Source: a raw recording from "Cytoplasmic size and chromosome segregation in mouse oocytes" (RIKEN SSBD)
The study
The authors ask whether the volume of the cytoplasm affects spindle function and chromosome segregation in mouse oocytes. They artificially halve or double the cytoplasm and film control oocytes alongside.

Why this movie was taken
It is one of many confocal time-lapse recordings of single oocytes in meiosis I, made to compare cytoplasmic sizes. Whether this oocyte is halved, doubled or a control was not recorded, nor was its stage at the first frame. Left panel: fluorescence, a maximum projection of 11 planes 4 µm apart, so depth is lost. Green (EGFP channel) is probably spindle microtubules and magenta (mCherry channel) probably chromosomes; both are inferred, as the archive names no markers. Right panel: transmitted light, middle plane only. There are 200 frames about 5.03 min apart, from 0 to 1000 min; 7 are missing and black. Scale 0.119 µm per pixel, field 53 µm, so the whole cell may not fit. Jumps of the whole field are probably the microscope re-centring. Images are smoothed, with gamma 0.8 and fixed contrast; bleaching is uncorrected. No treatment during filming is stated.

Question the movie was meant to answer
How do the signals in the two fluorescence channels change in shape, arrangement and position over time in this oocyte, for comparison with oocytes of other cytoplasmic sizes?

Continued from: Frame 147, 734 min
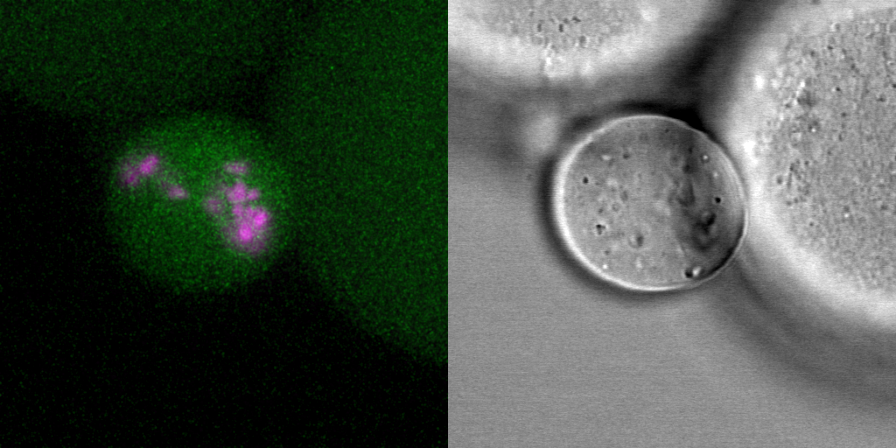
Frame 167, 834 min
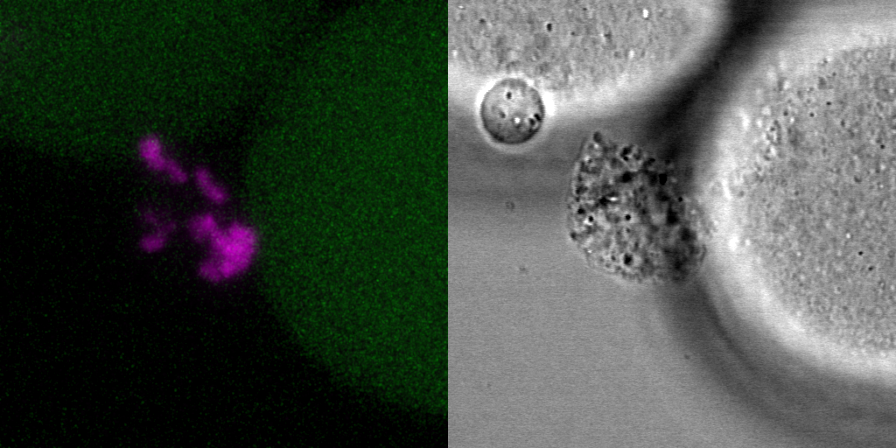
The polar body loses its last microtubules, swells and then dies by rupturing. Its chromosome array stretches to 22–23 µm by 754 min, almost the width of the cell, and the main group packs into a bright clump against the cortex by 764 min. The microtubule reporter, still about 1.6 times the cytoplasmic level around the chromosomes at 744 min, is nearly even by 769 min and no stronger there than elsewhere by 784 min. The cell then widens from about 23 µm at 759 min to 24 µm at 794 min while becoming rounder, which suggests swelling of up to a fifth in volume.

Between 794 and 799 min its smooth outline is gone and its diffuse reporter drops to background, leaving a coarse granular ghost that shrinks to about 16 by 18 µm by 834 min. Such abrupt loss of soluble protein fits membrane lysis better than bleaching, since the neighbouring cells stay fluorescent. First polar bodies commonly degenerate in mouse, but imaging stress could contribute.

The mCherry marker stays on the chromosomes, as expected of a chromatin-bound protein, but begins to dim. The chromosomes blur and settle with the ghost, so their movement is now passive collapse.

The large cell above, the oocyte, keeps its reporter, so the connection was very probably sealed. Its reporter-rich mass returns to view at 769–774 min with chromatin beside it, supporting a persisting meiosis II spindle.

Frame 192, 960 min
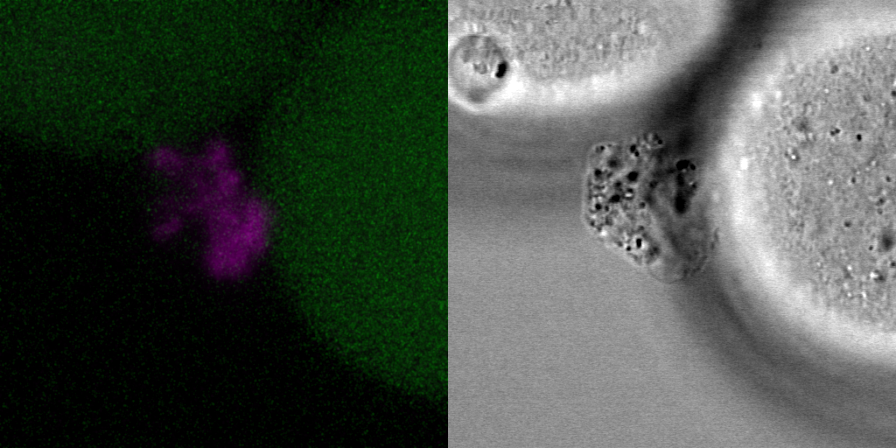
The ruptured polar body is now breaking down as a corpse: its chromatin is losing its chromosome structure. Clumps and strands remain recognizable until about 894 min. From 920 to 960 min they blur into a continuous cloud that loses about two fifths of its peak brightness but keeps nearly the same 14 by 17 µm extent, so the signal fills the gaps between chromosomes. Probably chromatin swells as condensing factors and ions leave the lysed cell, while nucleases or histone loss weaken the signal; bleaching could add to the dimming but not the merging. This is not a return to interphase, since no living cytoplasm remains to drive it.

The ghost stops shrinking at roughly 16 by 18 µm, so its collapse was largely over by 834 min. Its granules thin out on the side holding the densest chromatin, leaving a smooth zone inside a thin outline, perhaps swollen chromatin excluding debris within residual membrane or cortex.

Both large neighbours stay intact and reporter-filled, so the death remains confined to the polar body. Only a faint, out-of-focus glow of chromatin marker at the far edge of the oocyte, clearest around 915 min, shows that its chromosomes are still there; their meiosis II state cannot be read.

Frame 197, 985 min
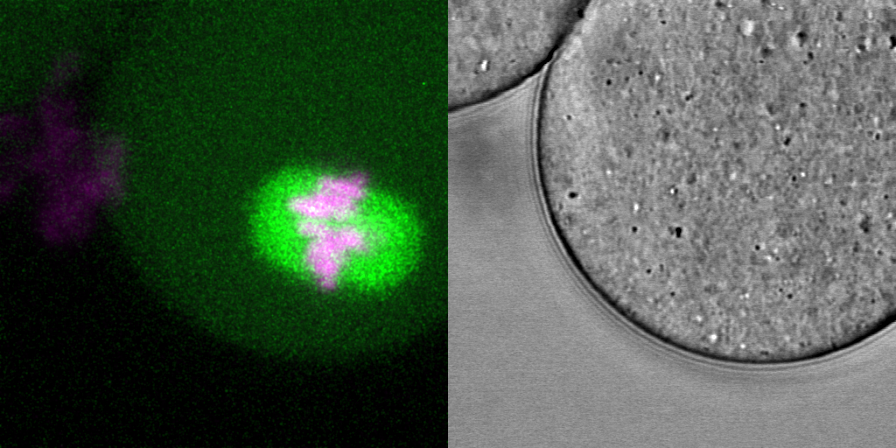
The second large cell beside the corpse, a neighbouring oocyte, holds a bipolar spindle with its chromosomes gathered around the equator and no sign of segregation. It is not the filmed oocyte. That cell is the one above the polar body, where the meiosis II spindle lay at 613–618 min, and its faint chromatin is still at the opposite edge at 975–980 min, when this spindle comes into view. The neighbour also has the brighter cytoplasmic reporter. The polar body's chromatin had become very dim, so the microscope may have re-centred on the next bright chromosomes; the sudden brightness is not new assembly.

The microtubule barrel is about 21 by 13 µm with blunt ends, more than 6 µm from the visible cortex. Coarse, elongated chromosomes form a ragged band about 13 µm across, so alignment is either incomplete or blurred by spindle tilt. These dimensions resemble the filmed oocyte's meiosis I spindle (20–22 by 12–13 µm) more than its meiosis II spindle, about 19 by 9 µm and within about 3 µm of the cortex. The neighbour is therefore probably still in meiosis I, having started later or progressed more slowly, although a meiosis II spindle cannot be excluded.

The corpse's chromatin stays cloudy and dims further, consistent with continued decay, although the depth shift also weakens it.

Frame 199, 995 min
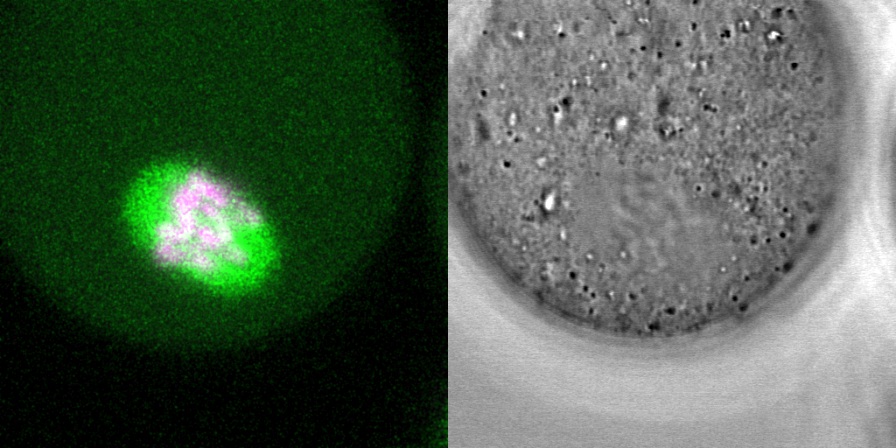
The neighbouring oocyte still holds a bipolar spindle without segregating its chromosomes, but these now look less aligned. The microtubule barrel keeps nearly the same size, about 20 by 13 µm, while the chromosomes change from a ragged band into a hollow cluster about 11 µm across in both directions, with separate bodies around and within it. The spindle axis has turned by nearly 20° in ten minutes and the cell has clearly shifted as the field moved, so a tilt that shows the belt more face-on is the simplest explanation. Real slippage of weakly attached chromosomes could contribute.

The organelle-poor spindle zone, with worm-like chromosomes inside it, is visible in transmitted light 5–6 µm from the visible cortex. In mouse, a metaphase II spindle normally sits tight against the cortex, so this position further supports meiosis I for this cell. A nearby cortex above or below this plane would be missed, so its stage is still an inference. The filmed oocyte is now out of view.

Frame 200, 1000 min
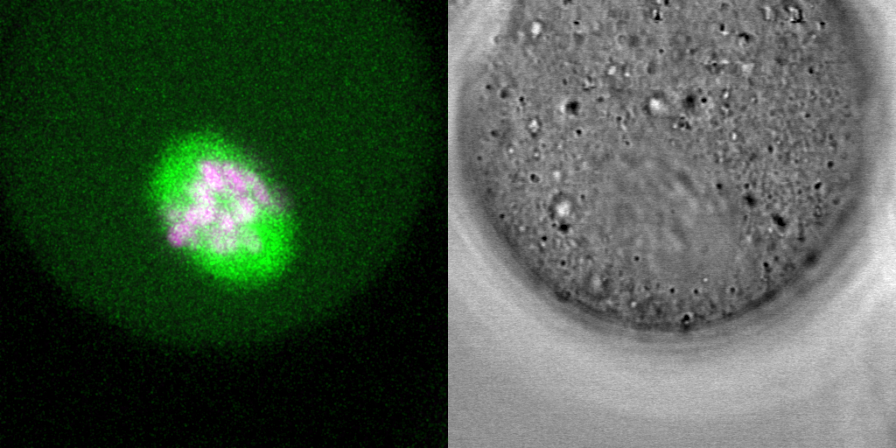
The neighbouring oocyte keeps its bipolar spindle and still does not segregate its chromosomes as the recording ends. The microtubule barrel stays about 20–21 µm long but turns by a further 15–20°, while nearby granules rearrange, so the cell is probably still rolling. The chromosomes remain an open cluster around a hollow centre, roughly 12 by 11 µm, and one bright body now protrudes from the spindle's flank.

The cluster's spread persists as the view changes, but two neighbouring frames cannot separate a tilted equatorial belt from genuinely incomplete alignment. Five minutes is also too short to tell an arrest from slow prometaphase. The spindle still lies 6–7 µm from the visible cortex, like the filmed oocyte's own meiosis I spindle. Because this spindle belongs to a neighbour, the movie documents the filmed oocyte's meiosis I division and polar body death, but not its final meiosis II state.

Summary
A mouse oocyte divides very unequally in meiosis I, keeping nearly all its cytoplasm while discarding one chromosome set. Here the germinal vesicle breaks down within about 10 min, and its chromatin collapses into a compact clump. Presumed microtubules thicken around the chromosomes from 30–50 min, form a rounded mass carrying bivalents on its surface by 75–80 min, and lengthen from about 90 min into a probably bipolar spindle 22–23 µm long by 141–161 min. Bivalents then gather at the equator and scatter again for hours, probably while attachments are corrected.

Homologues separate between 462 and 467 min. The midzone narrows as the polar body forms, reaching a midbody-like node by 523 min. The retained chromosomes build a probable meiosis II spindle by 558–603 min, then leave view apart from glimpses at the edge. The polar body keeps condensed chromosomes and a microtubule cloud that fades over about three hours, swells, ruptures between 794 and 799 min, and decays. The bipolar spindle at 985–1000 min belongs to a neighbouring oocyte.

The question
The movie answers this partly. Within meiosis I, the changes are clear. The chromosome signal goes from a shell around the nucleolus (0 min) to a clump (10–20), separate bivalents (75), an unstable equatorial band (161–462) and two sets 12 µm apart (467). The microtubule signal goes from diffuse to a rounded mass (40–80), a barrel about 19–23 µm long (116–462), a midzone (477–508) and a narrow node (523). The spindle stays 4–8 µm beneath the cortex until anaphase, and the cortex bulges over one set at 467 min.

Projection and rolling obscure alignment, and meiosis II is followed only briefly (558–618). The projected outline fits 56–57 µm, against roughly 67–78 µm for three other oocytes filmed in the same study whose treatments are also unrecorded. This favours halving without proving it, and one unclassified oocyte cannot show a size effect.

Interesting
1. The oocyte enters anaphase from a loose band about 7 µm deep, only an hour after bivalents are scattered over 10 µm at 397 min. The mouse meiosis I checkpoint is known to respond weakly to a few misaligned chromosomes (PMC3898714), but tilt may exaggerate the spread. Confidence is moderate. Three-dimensional kinetochore tracking with Mad2 imaging, and chromosome counts after division, would test it.

2. The polar body's microtubules outlast division by hours. Their contrast around the chromosomes is about five times the cytoplasm at 583–588 min, twice at 628–668 and 1.6 times at 734, and it is gone by about 784 min. The chromosomes split into two unequal groups as it fades. The slow loss is secure, because equally bright chromosomes later show no reporter excess; that the loss releases the chromosomes is a guess, since the cell also rolls. Three-dimensional imaging with a CDK1 sensor, nocodazole or cytochalasin would test it.

3. The polar body widens from about 23 to 24 µm in the half hour before it loses its diffuse reporter, while neighbouring cells keep theirs. Another oocyte in the study shows a similar order: its polar body loses its microtubule mass, rounds up, then becomes a reporter-free ghost. Lysis is very likely and swelling hints at osmotic failure; its cause is unknown. Propidium iodide, caspase and calcium reporters, different light doses and unfilmed siblings would test whether it is programmed, osmotic or light-induced.

